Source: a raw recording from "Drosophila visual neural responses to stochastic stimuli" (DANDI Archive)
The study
The authors manipulate ion channel expression in single cell types of the fly's motion-detection circuit and ask how the timing of excitatory and inhibitory inputs relates to the speed tuning of the direction-selective T4 and T5 cells. Mi1 is one of the excitatory medulla inputs to T4.

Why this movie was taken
It is one of many recordings of Mi1 calcium activity in control and manipulated flies shown visual stimuli. This living female Drosophila melanogaster carries RNAi against the glutamate-gated chloride channel in Mi1. One panel shows two-photon fluorescence (930 nm excitation) of GCaMP6f in Mi1 neurons in the optic lobe, brighter when calcium rises. The clip lasts 59.69 s (195 frames, about 0.31 s apart), each frame averaging 4 raw frames; times assume the stated 13 Hz rate (a series header says 3 Hz, taken as an error). It is an excerpt (raw frames 3983-4762 of 11576), so its zero is not the session start. What was shown during it is not stored; stripes or uniform flicker are probably stray stimulus light. Frames appear already motion-corrected, which can leave black margins or jumps; bleaching is uncorrected. Contrast is fixed within this movie only, orientation may be rotated or mirrored, and scale is not recorded. The clip was not chosen for its content and may be uneventful.

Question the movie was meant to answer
How does calcium in Mi1 neurons carrying this manipulation vary over time during a visual stimulation session, and where in the imaged structures?

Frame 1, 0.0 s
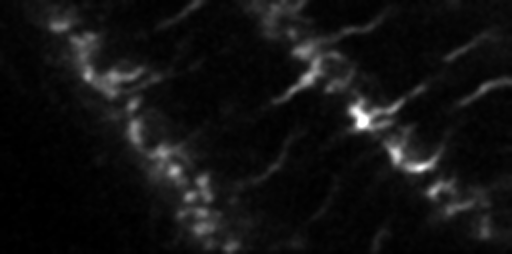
These are Mi1 neurons, columnar cells that cross the fly's medulla, with one in each visual column. In wild-type flies, L1 lamina neurons release glutamate onto Mi1, where the glutamate-gated chloride channel GluClα makes it inhibitory. Light silences L1, the inhibition lifts and Mi1 depolarises, making it an ON cell. Its cholinergic terminals in layers M9/M10 then excite T4 dendrites. RNAi targets this sign inversion, yet in earlier work ON responses in layer M1 survived Mi1-specific GluClα knockdown, not differing significantly from controls, probably because parallel routes, including GABA acting through Rdl, also create them (PMC6845231). Light-driven calcium may therefore persist here.

The Mi1 arbors form two bands joined by thin, roughly parallel neurites, one per column where the optical section catches them. Neurites continue beyond one band, while nothing labelled extends past the other. The band with neurites on both sides is therefore probably M5, and the beaded outer one the M9/M10 terminals, with M1 out of view.

GCaMP6f is brightest in one M5-like arbor, which reaches the display ceiling, and in its curved neighbour, while the terminal band is dimmer and more even. These columns may hold more calcium now, but indicator expression or depth in the focal plane could produce the same difference. With the stimulus unknown, this frame gives only a starting level.

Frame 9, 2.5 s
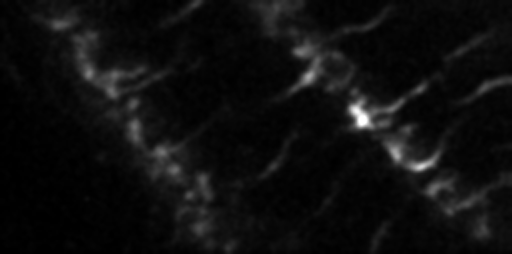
Calcium probably fell in the Mi1 terminals of the M9/M10-like band over this interval. They brightened slightly by 0.3 s, one bouton most, then lost about a third of their signal by 2.5 s, with the steepest loss between 0.3 and 1.2 s. The M5-like arbors lost only about a sixth. The brightest of them changed by about a tenth, but it is clipped by the display, so its apparent steadiness says little about its calcium. Because the two layers faded unequally, bleaching across the whole field is not a sufficient explanation.

A fall over several tenths of a second fits voltage-gated calcium entry easing while pumps and buffers clear the ion, with GCaMP6f's own decay included. If light was dimming in these columns, L1 would release more glutamate and Mi1 would hyperpolarise through any GluClα left, but the stimulus is unknown.

By 2.5 s some neurites had lengthened and others faded, which suggests the tissue also shifted in depth. Part of the fading may therefore be focus.

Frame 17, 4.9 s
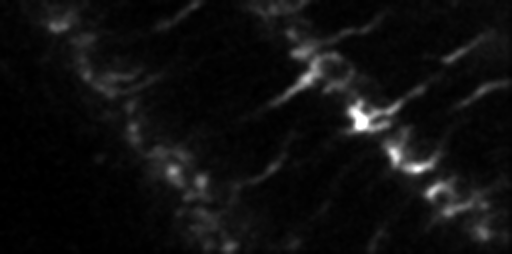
Mi1 calcium first probably rose in many columns, and then the two layers parted. At 3.1 s the M9/M10-like terminals brightened by about 40% and the M5-like arbors by about a quarter within one frame, and both held until about 4.0 s. Depolarisation spreading through whole Mi1 cells could produce this shared rise, and GCaMP6f is fast enough to report it.

The terminals then lost about 40% of their signal between 4.0 and 4.6 s, most clearly where they curve at one end of the band. The M5-like arbors also dipped at 4.6 s, but by 4.9 s they were well above their 2.5 s level, including the ring-shaped arbor beyond the curved one. Two boutons stayed bright among fading neighbours, so the terminal loss was uneven.

Following the slanted neurites, the dimmed terminals probably belong partly to different columns from the brightened arbors. Columns viewing different parts of a patterned stimulus could therefore explain the split. But some arbors and boutons changed their fine shape too, so a depth shift could contribute.

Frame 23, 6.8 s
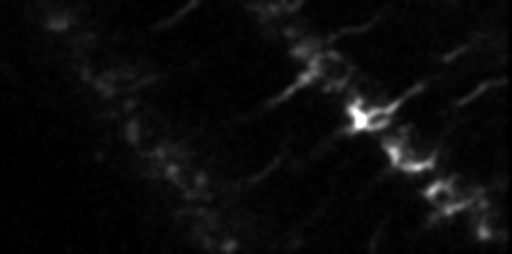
Mi1 terminals in the M9/M10-like band probably ended with less calcium, while the M5-like arbors mostly held theirs. The terminals faded through 5.5 s and were faint at 5.8 s, but the two bright boutons partly recovered by 6.2 s. Both dimmed again between 6.5 and 6.8 s, along with the neurite running toward them, while a bouton at the end of the band rebrightened.

The 5.8 s dip is probably movement, because arbors and neurites smeared together and then sharpened within one frame. The last drop is better evidence for calcium, as the brightest M5-like arbor stayed sharp and bright. Hyperpolarisation in only some columns could produce it, but so could a tilt that moves the terminal band out of focus. The small arbor at the far end of the M5-like band became sharper and brighter from 5.8 s, which also fits a changed focal plane. Neither change can be linked to light or to the channel knockdown without the stimulus and a control.

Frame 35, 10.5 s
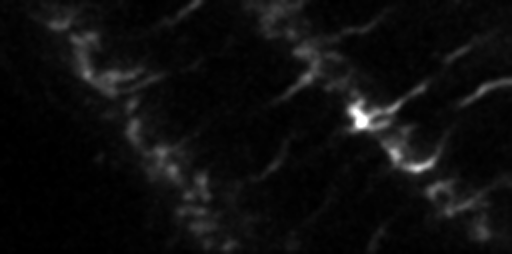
The Mi1 terminals in the M9/M10-like band regained signal while the ring-shaped M5-like arbor and its end neighbour lost it, reversing the divergence seen by 4.9 s. The terminals stayed faint through 8.9 s, then brightened by about two thirds within one frame at 9.2 s and kept climbing to twice their dim level by 9.8 s. Their dim spell had lasted about 4.6 s. A step this quick fits calcium entry during depolarisation better than a slow drift of the focal plane.

The ring-shaped arbor, its end neighbour and the small arbor at the far end of M5 rose together from 7.1 to 7.7 s. The ring and its end neighbour stayed high until 8.6 s, longer than the far arbor, and then lost more than half their signal by 10.5 s. Depolarisation shared by several neighbouring columns could produce this, so it is not a one-column event.

Depth drift also acted. The curved M5-like arbor gained a longer neurite and the far-end arbors changed their fine shape, so focus may have added to the exchange. The brightest arbor hardly changed, but it is clipped by the display. Opposite changes in the two layers are not what a single depolarisation of whole cells would give, so the cause remains open.

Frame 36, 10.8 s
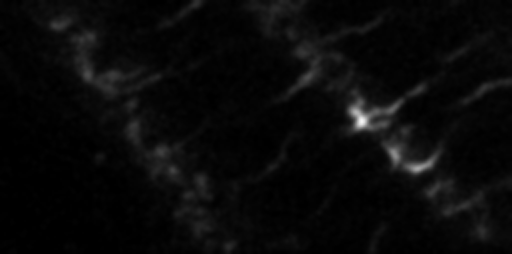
Mi1 GCaMP6f signal fell everywhere at once. Between 10.5 and 10.8 s, the M9/M10-like terminals lost about 40%, the M5-like arbors a quarter to two fifths, and the neurites joining or leaving them a third to a half, unlike the earlier exchanges in which one band gained as the other lost. The brightest arbor dropped out of saturation while its two branches stayed separate, and the terminals, curved arbor and neurites kept their shapes, so lateral smearing is unlikely.

A shared fall within about 0.3 s is compatible with GCaMP6f decay after calcium entry eases in all columns together. Widespread dimming of the visual scene could cause it, through glutamate from L1 acting on any remaining GluClα, but the stimulus is unknown. A brief axial movement or less excitation reaching the tissue would also lower arbors and neurites by similar amounts. With only one dim frame, a sustained calcium decline is not yet established.

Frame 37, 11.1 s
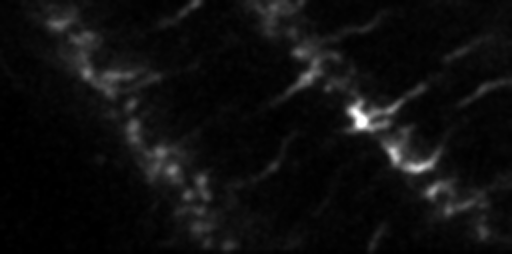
Mi1 signal returned in both bands within one frame, so the shared dip at 10.8 s was not the start of a sustained calcium decline. The M5-like arbors and the M9/M10-like terminals recovered to about their 10.5 s level or slightly above, and the brightest arbor is saturated again.

Most neurites joining or leaving the arbors recovered as fully as the arbors did, with only one beyond M5 staying dim. The dip therefore acted on nearly every labelled compartment alike, and the shapes on either side of it match. A momentary loss of excitation or a brief axial movement could do this. So could a very short, synchronous calcium fall, because GCaMP6f can fall and brighten again within about 0.3 s and all Mi1 cells would share a widespread change in light.

The two cannot be separated from one frame. Without the stimulus, this rebound cannot show how much ON response survives the knockdown.

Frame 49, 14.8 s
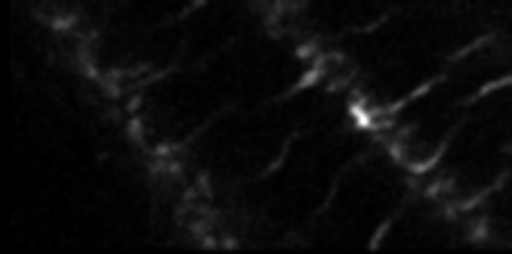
The Mi1 terminals held their brighter level for most of this interval and then began to dim again, while the M5-like arbors declined. The terminal signal fell by about a fifth between 14.5 and 14.8 s, most at the forked terminal. That is roughly 5 s after the terminals brightened at 9.2 s, which itself came about 5 s after their fall at 4.6 s. Calcium entry that switches with an alternating visual stimulus could keep such time, although two such spells are too few to be sure.

The plane also slid slowly through the arbors. The thin process between a bouton in the M9/M10-like band and the M5-like arbor facing it became much clearer from about 12.9 s. It had been faintly traceable before, and adult neurites would not grow this far in seconds. The curved M5-like arbor lost nearly half its signal by 14.8 s while the neurite leaving it became traceable further. Opposite changes within what looks like one cell fit focus better than falling calcium, although a slow calcium decline could add to the loss.

The process probably links one column's M5 and M9/M10 compartments, supporting the columnar reading at 4.9 s.

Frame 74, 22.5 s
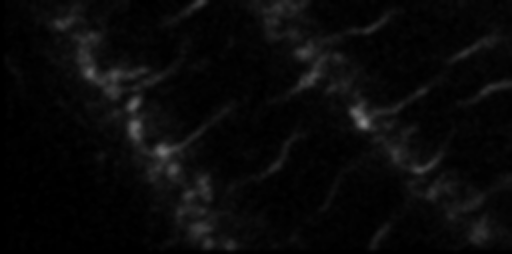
Mi1 terminals and M5-like arbors changed in opposite directions around a short shared peak. Both layers were low by 18.5 s. The M9/M10-like terminals then more than doubled between 18.5 and 19.7 s, with M5 rising over the same second. At 20.3 s the M5-like arbors lost about a quarter in one frame and went on falling to less than half their peak by 22.5 s, while the terminals stayed well above their dim level. M5 had also brightened briefly at 15.1 s, just after the terminals fell.

The terminals have now switched near 4.6, 9.2, 14.8 and 19.4 s, about every 5 s. Mi1 is known to rise and fall this way under alternating 5 s light and 5 s dark flashes (PMC13211874), so a periodic light stimulus probably drives the terminal calcium. The bright spells would then be the light phases, since Mi1 is an ON cell, but the stimulus record is missing.

The M5 arbors kept recognisable outlines as they dimmed, so focus explains their fall less easily. If the rhythm is visual, M5 calcium moving against its terminals is unexpected and needs another cause.

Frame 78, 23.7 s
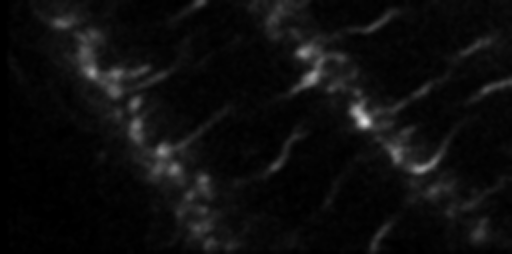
Mi1 calcium probably rose in many columns at once within the terminals' bright spell. At 23.1 s the M9/M10-like terminals gained about a third, and the brightest M5-like arbor and its curved neighbour more than half, all within one frame. The terminals gave back about half of that gain by 23.4 s, then stayed above their 22.5 s level, while M5 held and gained slightly by 23.7 s. GCaMP6f can rise this fast, and depolarisation spreading through whole cells could brighten both layers together.

The bouton and the M5-like arbor that seem to belong to one cell rose together, as did the neurite between them, which fits one cell depolarising. Neurites beyond M5 also brightened, as calcium or stronger excitation could cause, yet arbors at the far end of M5 did not, which argues against excitation alone. The ring on the other side of the brightest arbor became clearer, and a small change in depth may have added to the gain.

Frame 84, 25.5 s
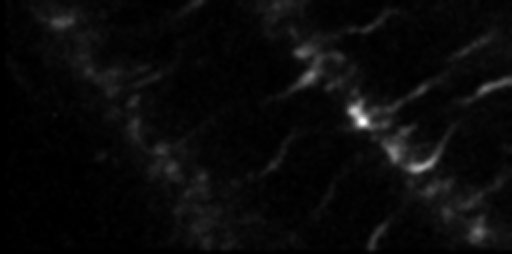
The Mi1 terminals in M9/M10 lost more than half their signal in about 1.2 s, ending a bright spell of about 5 s. They held until 24.3 s, fell by a third in one frame at 24.6 s and faded further by 25.5 s, keeping their places and much of their shape. Calcium entry easing at the end of a light phase, with extrusion and GCaMP6f decay following, would produce this, and it is the third such fall at nearly the same spacing.

The M5-like arbors did not follow as a group. The brightest and curved arbors dipped slightly and then rose a little above their 24.3 s level, and the small arbor at the far end of M5 rose by about half at 24.6 s.

In the column that seems to be one cell, bouton, connecting neurite and facing M5-like arbor all ended dimmer, the bouton by about two thirds, the neurite by half and the arbor by a fifth. A cell-wide fall that is weaker in M5 fits this column. The rise elsewhere in M5 could come from columns seeing a different stimulus or from a small tilt, but the arbors there kept their shape.

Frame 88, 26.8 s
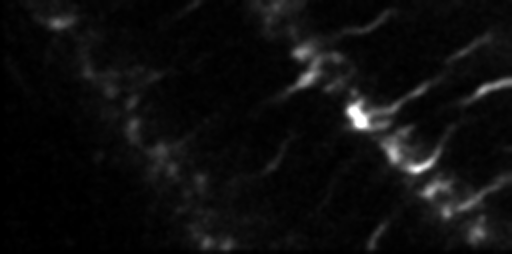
Mi1 calcium may have risen twice in the M5-like arbors while the M9/M10-like terminals stayed in their dim spell. At 25.8 s M5 brightened by about a third in one frame, and the terminals by about a quarter. The bouton and M5-like arbor that seem to belong to one cell rose together, by half or more, and their connecting neurite brightened too. Depolarisation of whole cells could produce this. Both layers had dropped back by 26.2 s.

At 26.8 s M5 nearly doubled in one frame, and the ring-shaped arbor beyond the curved one tripled, while the terminals as a band did not gain. Two boutons at their far end did brighten. The brightest, curved and ring-shaped arbors kept their shape, so a strong calcium rise in these columns is plausible and GCaMP6f can report it this quickly.

One neurite beyond M5 also tripled and the pattern of the neurites there changed, so movement or depth probably added to the jump. With only one bright frame, a sustained calcium rise is not established.

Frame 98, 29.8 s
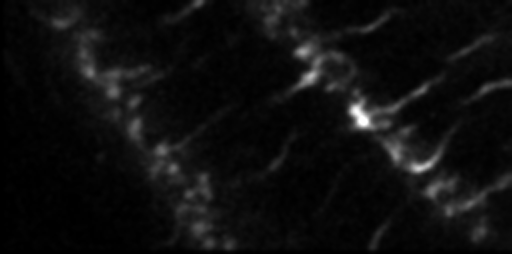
The Mi1 terminals in M9/M10 switched back to their bright level at the end of this interval, about 5 s after their fall at 24.6 s. They were dimmest at 28.0 s, began to recover from 28.3 s and nearly doubled between 29.2 and 29.8 s, with the forked terminal and the neurite from one bouton brightening in step. Renewed calcium entry at the start of a light phase would fit this timing. A slow return of focus would not be expected to keep a 5 s beat, although a small tilt locked to the stimulus could add to it.

The M5 rise at 26.8 s outlasted one frame. Several arbors and the neurites beyond them were brighter still at 27.4 s, then lost about a third by 28.0 s and rose again by 28.6 s. Depolarisation of several columns followed by calcium clearance could produce this, and GCaMP6f can follow it. But the brightest arbor's branches smeared at the peak, so movement probably contributed. As the terminals rose, M5 slipped down slightly. A uniform depolarisation of whole cells would have raised both.

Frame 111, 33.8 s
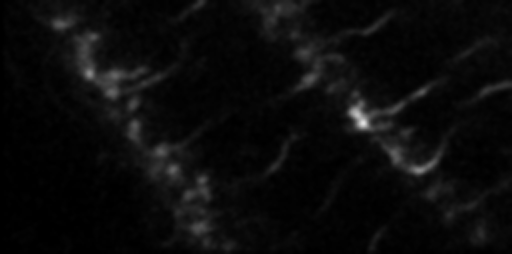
Mi1 terminals stayed in their bright state throughout, with a shared rise inside it. At 32.6 s the M9/M10-like terminals gained about 30% and the brightest and curved M5-like arbors about a sixth to a quarter, with a further small gain at 32.9 s. Depolarisation spreading through whole cells could raise calcium in both layers like this, and GCaMP6f can follow it.

The layers then parted. Between 33.2 and 33.8 s the brightest and curved M5-like arbors lost about 30% with their shapes intact, as easing calcium entry could produce, while the terminals fell only by about a fifth. The ring-shaped arbor beyond the curved one had already been falling since 32.3 s and lost more than half its signal by 33.8 s, far slower than the indicator's own decay. It brightened after the terminals dimmed at 24.6 s and fades now that they are bright, so its signal again runs against theirs. Calcium entry that differs between columns or layers could do this, as could a slight tilt in step with the cycle.

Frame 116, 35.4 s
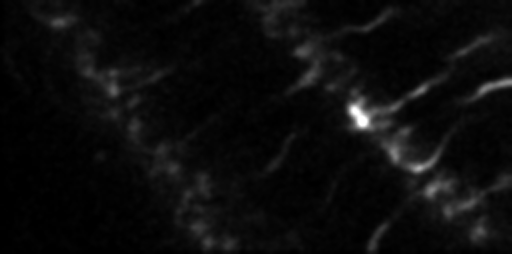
Mi1 terminals lost half their signal in a single frame at 34.8 s, and M5-like arbors then brightened. The terminals had been bright for about 5 s, so this is the same beat as the falls at 4.6, 14.8 and 24.6 s. Calcium entry stopping as a light phase ends, with GCaMP6f decay, fits a drop this abrupt.

The M5-like arbors had stayed low since 33.8 s and dipped slightly with the terminals at 34.8 s. The brightest then rose by 40% by 35.1 s and its curved neighbour followed by 35.4 s, both keeping their shape. The ring-shaped arbor beyond the curved one tripled over the same two frames. Calcium entry could produce such rises within GCaMP6f's response time, and the stagger could reflect columns viewing different parts of a stimulus.

Neurites beyond M5 brightened strongly and changed their pattern, so movement contributed at least there. A depolarisation shared by whole cells does not fit the exchange, but neither does a slow drift of focus, because the terminal step is too quick and too regular.

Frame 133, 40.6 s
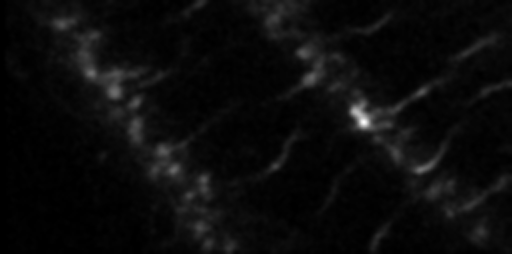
The Mi1 terminals stayed dim until 39.1 s and then returned to their bright state, completing another spell of about 5 s. They rose by about 60% between 39.1 and 39.7 s, as calcium entry at the start of a light phase could produce.

M5 ran largely the other way. The brightest and curved arbors dimmed by 36.3 s, rose by about half to a high level from 37.5 to 39.1 s with stable shapes, and fell after the terminals had brightened. The ring-shaped arbor beyond the curved one was high throughout the terminals' dim spell and then lost more than half its signal. At 40.3 s both layers dipped in one frame, and only the terminals recovered by 40.6 s.

The bouton and facing M5-like arbor that seem to belong to one cell did not oppose each other for most of this time. Both were low near 36.6 s and both rose toward 39.4 to 39.7 s, with their connecting neurite clearing as they did, and only after 39.7 s did the arbor slip while the bouton held. Depolarisation of that one cell could explain the joint rise, with some tilt added.

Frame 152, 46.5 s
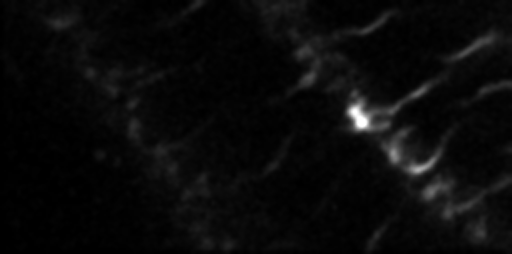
Mi1 calcium probably rose and fell abruptly across many columns at 44.6 s. In that one frame the brightest M5-like arbor more than doubled and its curved neighbour nearly did, the M9/M10-like terminals gained about half, and the bouton, neurite and M5-like arbor that seem to be one cell all brightened, the bouton by about three quarters. At 44.9 s all of them halved, or nearly so. Depolarisation spreading through whole Mi1 cells could produce the rise, and the fall is near the limit of what GCaMP6f decay allows. The ring-shaped arbor beyond the curved one did not brighten with them, which argues against a simple excitation increase, and the outlines stayed recognisable.

That fall also ended the terminals' bright spell, about 5 s after they brightened near 39.7 s, and they stayed faint to 46.5 s. M5 had been dim through the terminals' bright spell. It recovered from 45.5 s and by 46.5 s was about as bright as at 44.6 s or brighter, with the ring now included.

The terminals therefore keep the 5 s beat, and M5 again rises as they dim. A light cycle would explain the beat, while the opposite course of M5 remains unexplained.

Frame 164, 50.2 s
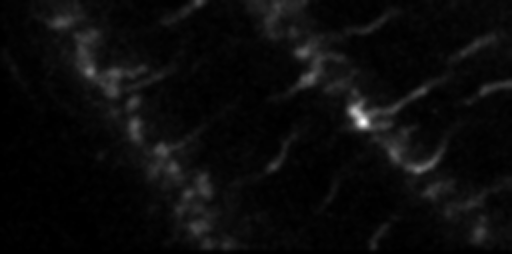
The Mi1 terminals in M9/M10 switched back to their bright state between 48.9 and 49.5 s, nearly doubling, about 5 s after they fell at 44.9 s. They then held to 50.2 s with the forked terminal clearing. Calcium entry at the start of another light phase fits this timing.

M5 overlapped with that rise only briefly. Its arbors dipped at 48.3 s, and the brightest one was up again by 48.6 s, before the terminals moved. By 49.5 s both layers were bright, including the bouton and M5-like arbor that seem to belong to one cell, whose connecting neurite was already traceable at 48.9 s. Depolarisation spreading through that cell could raise calcium in both compartments. By 50.2 s the M5-like arbors had lost about a fifth.

The ring-shaped arbor beyond the curved one fell by half by 48.6 s, partly rebounded at 49.2 s and fell again, so it did not decline smoothly. The small arbor at the far end of M5 peaked alone at 48.9 s, as calcium in one column or a depth shift could produce.

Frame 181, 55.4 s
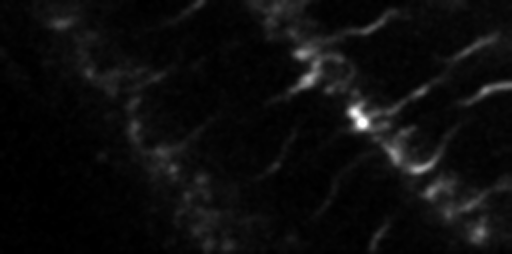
Mi1 terminals completed another bright spell, with a strong shared rise near its end. Both layers brightened modestly at 52.9 s. At 53.8 s the M9/M10-like terminals gained about two thirds and the M5-like arbors slightly less within one frame, and the bouton that seems linked to M5 doubled together with its facing arbor's rise. Depolarisation spreading through whole cells fits this, and neurites brightened too, so a change in light collection could add to it.

Both layers fell by about a third at 54.5 s, ending the terminals' spell about 5 s after it began near 49.5 s. M5 then more than doubled by 55.4 s, its brightest arbor keeping the same branches, as rapid calcium entry could produce, while the terminals faded further.

The ring-shaped arbor beyond the curved one and the neurites beyond M5 brightened with that late rise. M5 again gains just as the terminals go dim. If the terminals' bright phase is light, this M5 gain comes with light going off and would not be an ordinary ON response.

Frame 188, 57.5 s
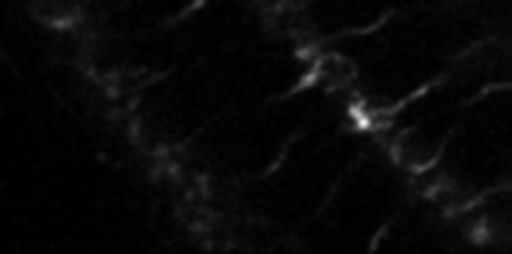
Mi1 calcium probably fell, rose and eased again across many columns, with both layers moving together inside the terminals' dim spell. The bright M5 state at 55.4 s was brief: by 55.7 s the brightest M5-like arbor, its curved neighbour and the M9/M10-like boutons had all lost about a third, and they stayed low at 56.0 s. By 56.6 s the brightest arbor was saturated again and the terminals had regained nearly half, then both layers declined through 57.5 s. The brightest arbor and the ring further along M5 kept their outlines, so focus explains this swing poorly.

Depolarisation spreading through whole Mi1 cells could produce it, and GCaMP6f can follow these steps. Fluctuating excitation alone fits poorly, because the small arbor at the far end of M5 stayed dim at 56.6 s and recovered as the others fell. The curved arbor faded more than the brightest one, so columns also differed.

This swing is quicker and smaller in the terminals than their 5 s switching, so it is a second, faster component. Without stimulus timing it cannot be called a surviving ON response.

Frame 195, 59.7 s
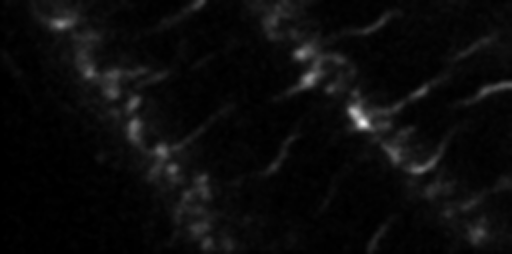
The Mi1 terminals returned to their bright state as the clip ended, about 5 s after they dimmed at 54.5 to 54.8 s. They rose steeply from 59.1 s and gained about two thirds by 59.7 s, with the neurite from one bouton toward its facing M5-like arbor brightening too. At 58.5 s both layers had risen briefly, M5 by about a fifth and the terminals by more than a third, as depolarisation of whole cells could produce. M5 then fell by about a quarter at 59.4 s as the terminals recovered, and the ring-shaped arbor beyond the curved one faded.

Across the clip the terminals switched between bright and dim about every 5 s, a 10 s cycle like the 5 s light and 5 s dark flashes used for Mi1 in other work (PMC13211874). This makes a periodic, probably visual drive the best explanation for the terminal signal. The M5-like arbors beside the brightest one ran against it with their shapes intact. That could be calcium of opposite sign or a small tilt locked to the stimulus, since the tissue also shifted slightly in the same rhythm. Without the stimulus record, the light phase cannot be assigned with certainty, and control flies are needed to show what the knockdown changed.

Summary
Mi1 neurons carry visual signals column by column through the medulla, from arbors in M1 and M5 to cholinergic terminals in M9/M10 that excite T4. In wild-type flies, L1 glutamate inhibits Mi1 through GluClα, so light lifts inhibition and calcium rises. Knockdown targets this step, but earlier work found ON responses intact after Mi1-specific GluClα RNAi, so parallel routes probably support them (PMC6845231).

The two Mi1 bands seen here are probably M5 and M9/M10. The terminals switched between a bright and a dim state about every 5 s: they fell near 4.6, 14.8, 24.6, 34.8, 44.9 and 54.5 s and rose near 9.2, 19.4, 29.5, 39.4, 49.5 and 59.4 s. After the first cycle the bright state averaged about 1.8 times the dim one. The brightest, curved and ring-shaped M5-like arbors tended to run the opposite way, the ring most strongly, while arbors further along M5 hardly followed the cycle. On top of this, both bands shared fast swings of a few tenths of a second, with rises near 3.1, 19.7, 23.1, 32.6, 44.6, 53.8 and 56.6 s and a one-frame dip at 10.8 s. Both bands ended dimmer than they began, which uncorrected bleaching and early depth drift could cause.

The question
The movie answers much of the question. Mi1 signal varied on two scales, a 10 s cycle strongest in the terminals and fast swings shared by both layers. The cycle matches the 5 s ON and 5 s OFF flashes shown to Mi1 in other work (PMC13211874). A control fly in this dataset, and another fly with this knockdown, also showed cycles of about 10 s. A periodic visual drive is therefore probable, and as Mi1 is an ON cell the terminals' bright state is probably the light phase, but no stimulus record confirms either. If so, light-driven calcium survives in these terminals.

The M5 changes are less certain. In those two other flies both labelled bands rose and fell together, so opposite phases are unusual. The M5 arbors kept the same shapes in both states, and focus drift was mainly confined to the first 12 s, which weakens tilt as the explanation. But the tissue shifted slightly in the same rhythm, so a stimulus-locked tilt remains possible. The brightest arbor saturates, hiding its peaks. One clip cannot show what the knockdown changed.

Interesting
First, several M5-like arbors rose as the terminals dimmed. Calcium in M5 dendrites might respond to light with the opposite sign. In other work, strong block of chloride channels with picrotoxin made Mi1 dendritic calcium fall slightly in light (PMC6845231), so the knockdown could favour this. Confidence is low, because stimulus-locked movement or columns seeing different parts of the screen would also do it. Volumetric imaging with a calcium-insensitive red marker under timed flashes, in control and knockdown flies, would test it.

Second, both layers shared fast swings, as at 44.6 and 53.8 s, and the bouton and facing M5-like arbor that seem to be one cell moved in the same direction in about two thirds of frame-to-frame steps. This fits depolarisation of whole cells, from visual input or spontaneous drive, but fluctuating light collection or motion could add to it. Confidence is moderate that calcium contributed. Recording in darkness, with behavioural state monitored and the same red marker, would separate these.

Third, one M5-like arbor was usually far brighter than most others. Its column may hold more resting calcium, or that cell may express more indicator. A red reference or fluorescence-lifetime calcium sensor, compared across depths and control flies, would distinguish these.

